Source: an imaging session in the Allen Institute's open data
# A small eye movement hands the same picture to different cells in visual cortex

A mouse watched eight photographs flash on a screen for an hour, with nothing to do and nothing to earn. The experiment treats each repeat of a photograph as the same stimulus. The excitatory cells in the upper layers of her primary visual cortex did not. About seven times a minute her eye jumped sideways by a few degrees, and a partly different set of cells took over the picture. On average, the first flash after such a jump excited the population about as much as a switch to another photograph did.

Some of what looks like unreliability in this circuit was therefore probably a report of a retinal image that had moved. Two further influences set the size of that report. The cells answered most strongly when the eye was held off-centre, and when the mouse had only just begun to run.

## The circuit and the experiment

Layer 2/3 of primary visual cortex receives input from layer 4, the main target of the visual thalamus, and passes its result to higher visual areas. Each excitatory cell responds to particular arrangements of light and dark within a small region of the retina, its receptive field. Local inhibition keeps most cells quiet most of the time, and signals related to movement and arousal adjust how readily they fire.

This Allen Institute session followed 578 excitatory cells in one plane, 175 µm deep, in a head-fixed, four-month-old female mouse. The cells carried the slow calcium indicator GCaMP6s. "Activity" below means the summed size of their calcium events, an indirect measure that favours bursts of spikes.

The mouse had been trained to lick when a picture changed, using a different set of pictures. She had seen the present set in just one earlier session, and on this day the water spout was withdrawn. Each picture appeared for a quarter of a second, followed by half a second of grey, and repeated about twelve times before another replaced it. There were 351 changes and 166 omitted flashes. Five minutes of grey came before and after, and a short film, shown ten times, closed the session.

She ran for about 30% of the hour and made 403 saccades, the quick jumps of the eye, typically of 6°. Her eye moved mainly horizontally, over a range of about 13°. These angles are approximate, because they assume standard eye and camera dimensions. Zero is her median eye position. Ranges in brackets are 95% confidence intervals within this one session.

## A few cells carry each picture

Activity began to rise about 80 ms after a picture appeared and peaked near 160 ms. Nearly two thirds of the cells, 371, distinguished among the pictures, but most did so with rare events. An ordinary repeated flash clearly activated only about six cells, and 45 cells supplied half of all the response.

A group of 139 selective cells answered more than one in ten flashes of their best picture. These are called the regular responders below. Only 21 of them answered more than half of those flashes. For 110, no second picture drew even half the response of the first. Even so, the population identified the picture on 96% of single held-out flashes.

The quiet majority was not simply unresponsive. The film reliably drove 146 cells, and 105 of those lay outside the regular responders. Such sparseness is well known in this layer, including in this task (Garrett et al., 2020, eLife). It probably reflects narrow feature tuning combined with a high firing threshold, so that eight pictures suit only a minority of cells.

## Eye position decides which cells respond

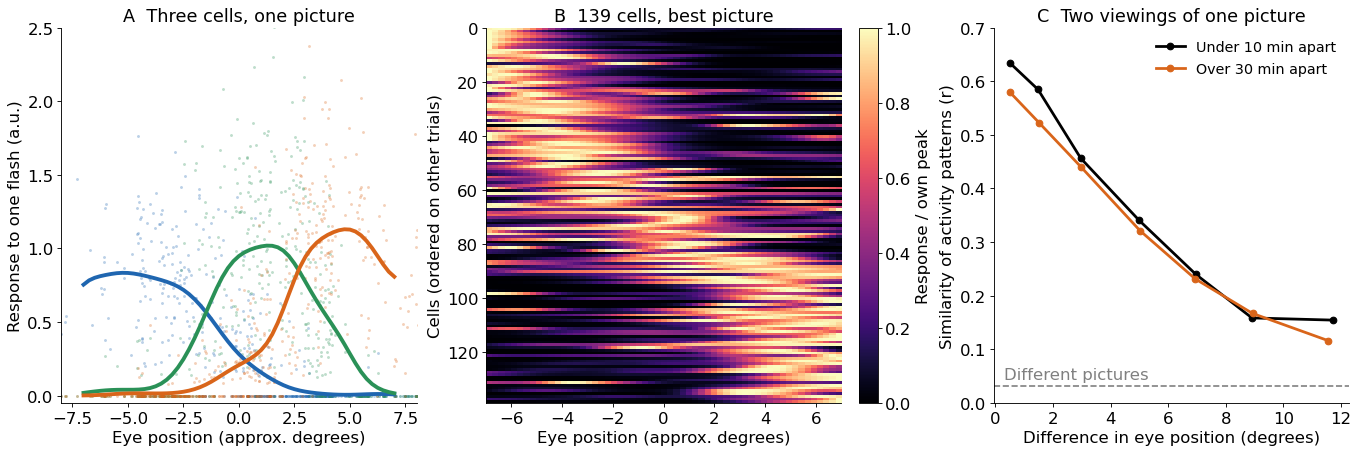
Panel A shows three especially clear cells that prefer the same photograph. One responds when the eye points to one side, one when it is near the middle, and one when it points to the other side. Together the regular responders cover the whole range of eye positions (panel B). In 91 of the 139, the response to the best picture differed more than fivefold between the two sides, and the two sides were favoured about equally often.

Picture identity alone predicted 6% of the typical regular responder's flash-to-flash variation on held-out trials. Picture and eye position together predicted 17%, whereas picture, running and pupil size predicted 10%. Most variation thus remained unexplained. In 98 of the 139 cells, eye position still mattered after allowing for running, pupil size, brain motion, repetition and elapsed time.

The whole pattern of activity shifted accordingly (panel C). Two viewings of one picture, each averaged over about eight flashes, produced patterns that correlated at 0.60 when the eye was within 1° of the same position (0.45 for single flashes). The correlation fell to 0.32 at a separation of 4–6° and to 0.16 beyond 8°. Different pictures gave 0.03. The decline was nearly identical when the mouse sat still. A readout that learned the pictures with the eye on one side was about 97% correct there, but only 57–68% correct on the other side, where chance was 12.5%.

The probable mechanism is that the eye slides an edge or texture into one receptive field and out of another. Alternatively, each cell might receive an eye-position signal that scales all its responses, or slip out of focus, since the brain shifted slightly with eye position (a correlation of about 0.7 at rest). Either way, a cell should favour the same side for every picture. Among 120 cells that responded to two pictures, the favoured side agreed across separate trials of one picture 85% of the time, but across the two pictures only 59% of the time, little above chance. Neighbouring cells agreed no more than distant ones. This points to a mainly retinal effect, although the population also carried some information about eye position that transferred between pictures.

## Preferences hold for the hour while responses shrink

Time changed the code far less than gaze did. Of the 139 regular responders, 123 kept the same best picture from the first half hour to the second, close to the 128 that agreed between interleaved sets of trials. Only 60 kept it between the two sides of gaze, though most of the others faded on one side rather than answering a second picture as strongly. With the eye in the same place, viewings less than ten minutes apart correlated at 0.63 and viewings more than thirty minutes apart at 0.58. Half an hour altered the pattern about as much as moving the eye by one degree.

Response size did decline. With the mouse at rest, repeated pictures evoked 27% less activity in the last twenty minutes than in the first twenty, and nearly all of that fall had happened by the middle twenty. Resting fluorescence stayed within 2%, which argues against fading of the indicator but does not exclude a slow drift of focus. Other work finds that excitatory cells respond less to long-familiar pictures than to new ones (Garrett et al., 2020). These cells, in their second session with the pictures, may have been partway through that habituation, losing strength while keeping their selectivity.

## A saccade boosts the next response, most of all at rest

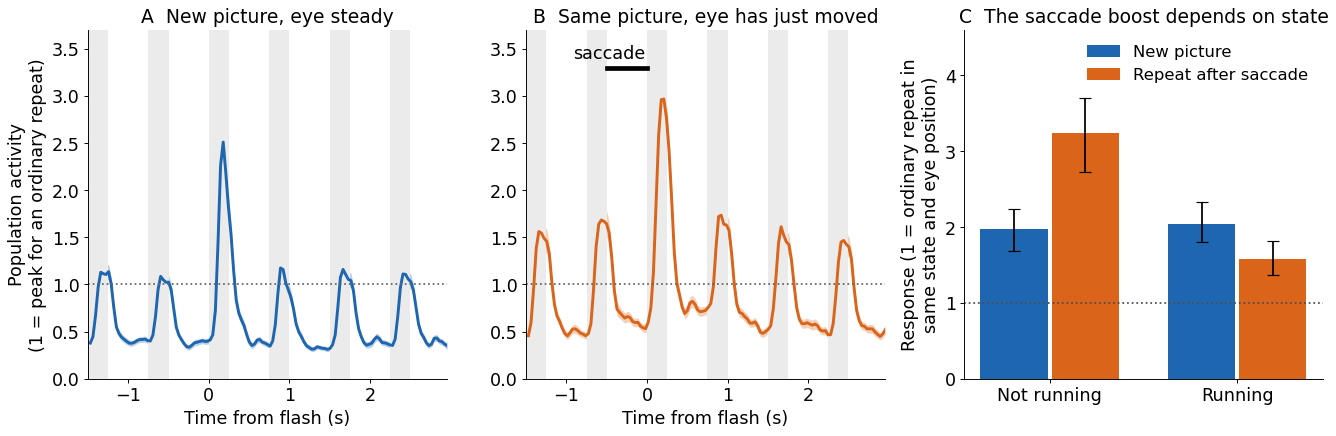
With the eye steady, a change of picture evoked 2.1 times (1.8–2.3) the response to an ordinary repeat. The excess was almost gone by the second flash (panel A). On nearly two hundred flashes the picture stayed the same but the eye had jumped during the preceding grey, and the response was 2.9 times (2.5–3.3) the ordinary one (panel B). The number of clearly active cells rose from about 6 to 15 after a change and to 19 after a saccade.

Saccades tended to come when the cortex was already more responsive, as the raised earlier peaks in panel B show. After allowing for running, eye position and time, each event roughly doubled the response. That match is only an average (panel C). A change doubled the response whether or not the mouse ran. A saccade multiplied it by 3.3 (2.7–3.7) when she was not running, but by only 1.6 (1.4–1.8) when she was. A boost remained after saccades with no pupil dilation, and after those with the least brain motion.

The cells handed over within a single flash. Those whose tuning, measured on other trials, suited the new eye position increased their activity ninefold. Those suited to the old position lost more than half of theirs. Both saccades and changes also drew in cells that normally ignored the picture on the screen. Such cells supplied about a quarter of an ordinary response but roughly half or more of the extra activity.

Adaptation tied to retinal position probably explains part of the boost. Repetition weakens the particular inputs that a picture drives, and either a new picture or a displaced one reaches rested inputs. On this reading, the cortex's response to change needs no knowledge that anything in the world has changed.

Movement probably contributes too. Most saccades at rest came with a jolt of the brain, a sign of body movement, and such fidgets raised the response 1.6-fold (1.5–1.9) even when the eye stayed put. The saccade boost also lingered for two more flashes. Mouse visual cortex is known to receive non-visual saccade input from the pulvinar, a thalamic nucleus (Miura and Scanziani, 2022, Nature). Here, saccades across a steady grey screen raised activity by 26%, an increment roughly an eighth of that seen with a picture. Such an input is too small to explain the effect by simple addition, but it could amplify the visual response.

The mouse herself barely reacted to picture changes. A saccade followed within a second after 9% of changes and 11% of ordinary repeats, and her pupil widened by less than an extra 1%.

## An off-centre eye brings a larger response

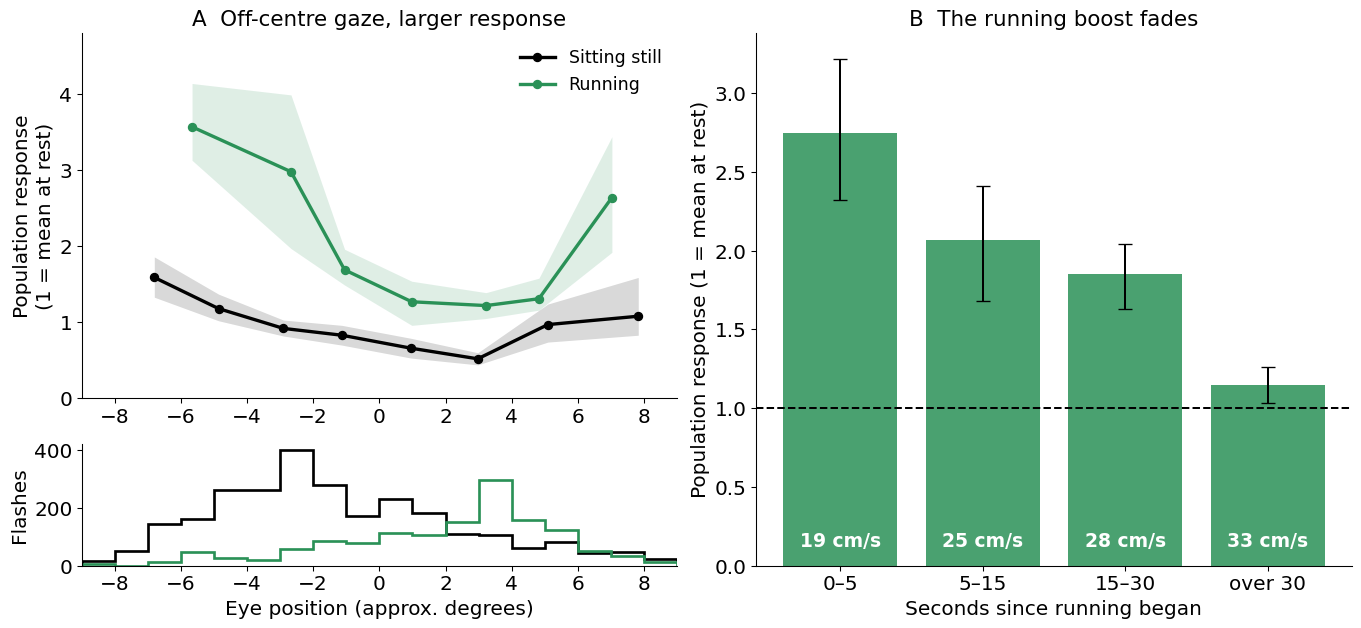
If eye position merely exchanged one set of cells for another, total activity should stay about level. Instead it formed a lopsided valley (panel A), even leaving aside the first flash after each saccade. In the resting mouse the response was smallest near +3°. It was 2.5–3 times as large at the far negative positions and 1.5–2 times at the far positive ones. The valley had its floor in the same place during running, and it survived allowance for pupil size and time since the last saccade. Six of the eight pictures showed a rise on both sides. A saccade away from the floor raised the response 2.5-fold over the flash before, whereas one towards the floor left it unchanged, although both doubled what was usual where the eye landed.

The effect depended on having something to see. At rest, activity with the eye beyond −4° was 1.8 times (1.5–2.2) that near the valley floor during the pictures, and also 1.8 times (1.1–3.1) at matched moments of the film. On steady grey the ratio was only 1.1 (0.9–1.4).

One guess is that familiarity is stored in retinal coordinates. The floor of the valley lay where the eye usually rested during running. If she also held it there in her earlier session, those would be the views that the cortex had learned to damp, and an off-centre view would still be comparatively new. Two observations lean this way. The ratio grew from 1.4 to 1.8 to 2.4 across thirds of the hour, although the estimates overlap. And responses fell by about 8% (3–13%) for each doubling of earlier exposure to the same picture at the same eye position.

Against this guess, the floor did not lie at her commonest resting position, near −2°. Exposure to other pictures at the same position also had an effect that could not be clearly told apart from the picture-specific one. A second guess is that an off-centre eye marks an effort to orient, which raises visual gain. Saccades in head-fixed mice are known to accompany attempted head turns (Zahler et al., 2021, eLife), and the brain's shift with eye position suggests a held posture. Allowing for that shift left the negative side of the valley intact but made the positive side uncertain. This session cannot decide between the two guesses.

## The boost from running fades while the mouse keeps running

Running raised the response to repeated pictures 1.7-fold on average, a familiar result that hides a steep time course (panel B above). In the first five seconds of a bout the response was about 2.7 times its resting size, or 2.3 times counting only long bouts. After thirty seconds it was only 1.15 times. Meanwhile average speed rose from 19 to 33 cm/s, and the pupil went from 31% to 45% wider than at rest. The decline appeared within eight of the nine bouts that lasted over forty seconds. On steady grey, running changed mean activity by less than 10%, so it mainly amplified visual input.

Part of the fading came from the eye, which settled near the floor of the valley during running. With eye position and saccades accounted for, the boost still fell, from 2.6-fold to 1.5-fold. For a few seconds after long bouts, responses dipped to 60–70% of their resting size.

Other work shows that noradrenergic axons in cortex are most active around the start of walking and then decline, while cholinergic axons stay active throughout (Reimer et al., 2016, Nature Communications). A brief noradrenergic boost on top of a smaller, sustained cholinergic one would fit these cells. Neither transmitter was measured, but responses were also larger while the pupil was actively widening, which that study links to noradrenaline.

The eyelids narrowed during 8% of flashes, in episodes lasting up to about a minute. Most looked more like grooming than drowsiness: the eyeball jittered, the wheel rocked and the pupil was no smaller than at rest. The population stayed at least as active as in ordinary rest, but identified the picture on only 82% of flashes against about 95%, probably because the view was disturbed.

## When pictures stop, other cells take over

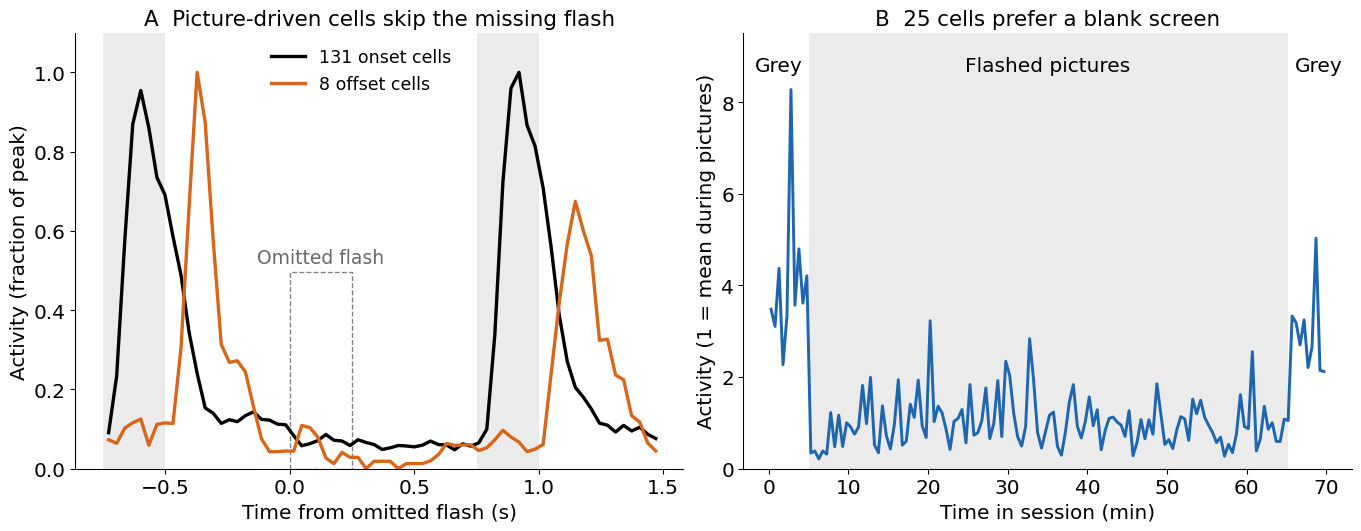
An omitted flash produced no population surge. Activity stayed within 4% of its level in the preceding grey. Eight regular responders normally peaked after their preferred picture had disappeared, and they too stayed silent when it was omitted (panel A). They therefore follow the picture's removal, probably through the opposite change in local contrast, and do not keep time with the rhythm.

Sixteen cells, about 3%, were more active during omissions than during normal flashes, though none answered more than about a third of them. They might be taken for detectors of a broken expectation. But 15 of the 16 were also more active during the long grey periods than during the picture hour, and in those periods no flash was due. Release from picture-driven inhibition is the simpler account.

Steady grey indeed had its own population. Twenty-five cells, only four of them among those sixteen, stood out in the opening grey period and quietened when the pictures began (panel B). Twenty-one of them rose again in the closing grey an hour later, with the typical cell doubling its activity. At rest, the average cell was about as active on grey as during the pictures. The pictures chiefly changed which cells fired and when.

About a second after the film ended, population activity briefly reached 16 times its average for the picture hour, close to the largest surge of that hour. The pupil then dilated sharply, as if the screen had gone dark, but this happened once and an 8° saccade came just before it.

## How far this reaches

These are correlations from one plane in one mouse, whose eye movements were her own choice. The pictures were not available for inspection and receptive fields were not mapped, so the retinal explanation is inferred. Light from surrounding axons and dendrites leaks into these cells' signals. The counts of clearly active cells include only events that stood well above that background, and the effects of changes, saccades, off-centre gaze and running kept nearly the same size under that stricter standard. The firmest conclusion is that these cells held stable preferences for a picture at a particular eye position, and that a shift of about five degrees halved the resemblance between two responses to the same scene.

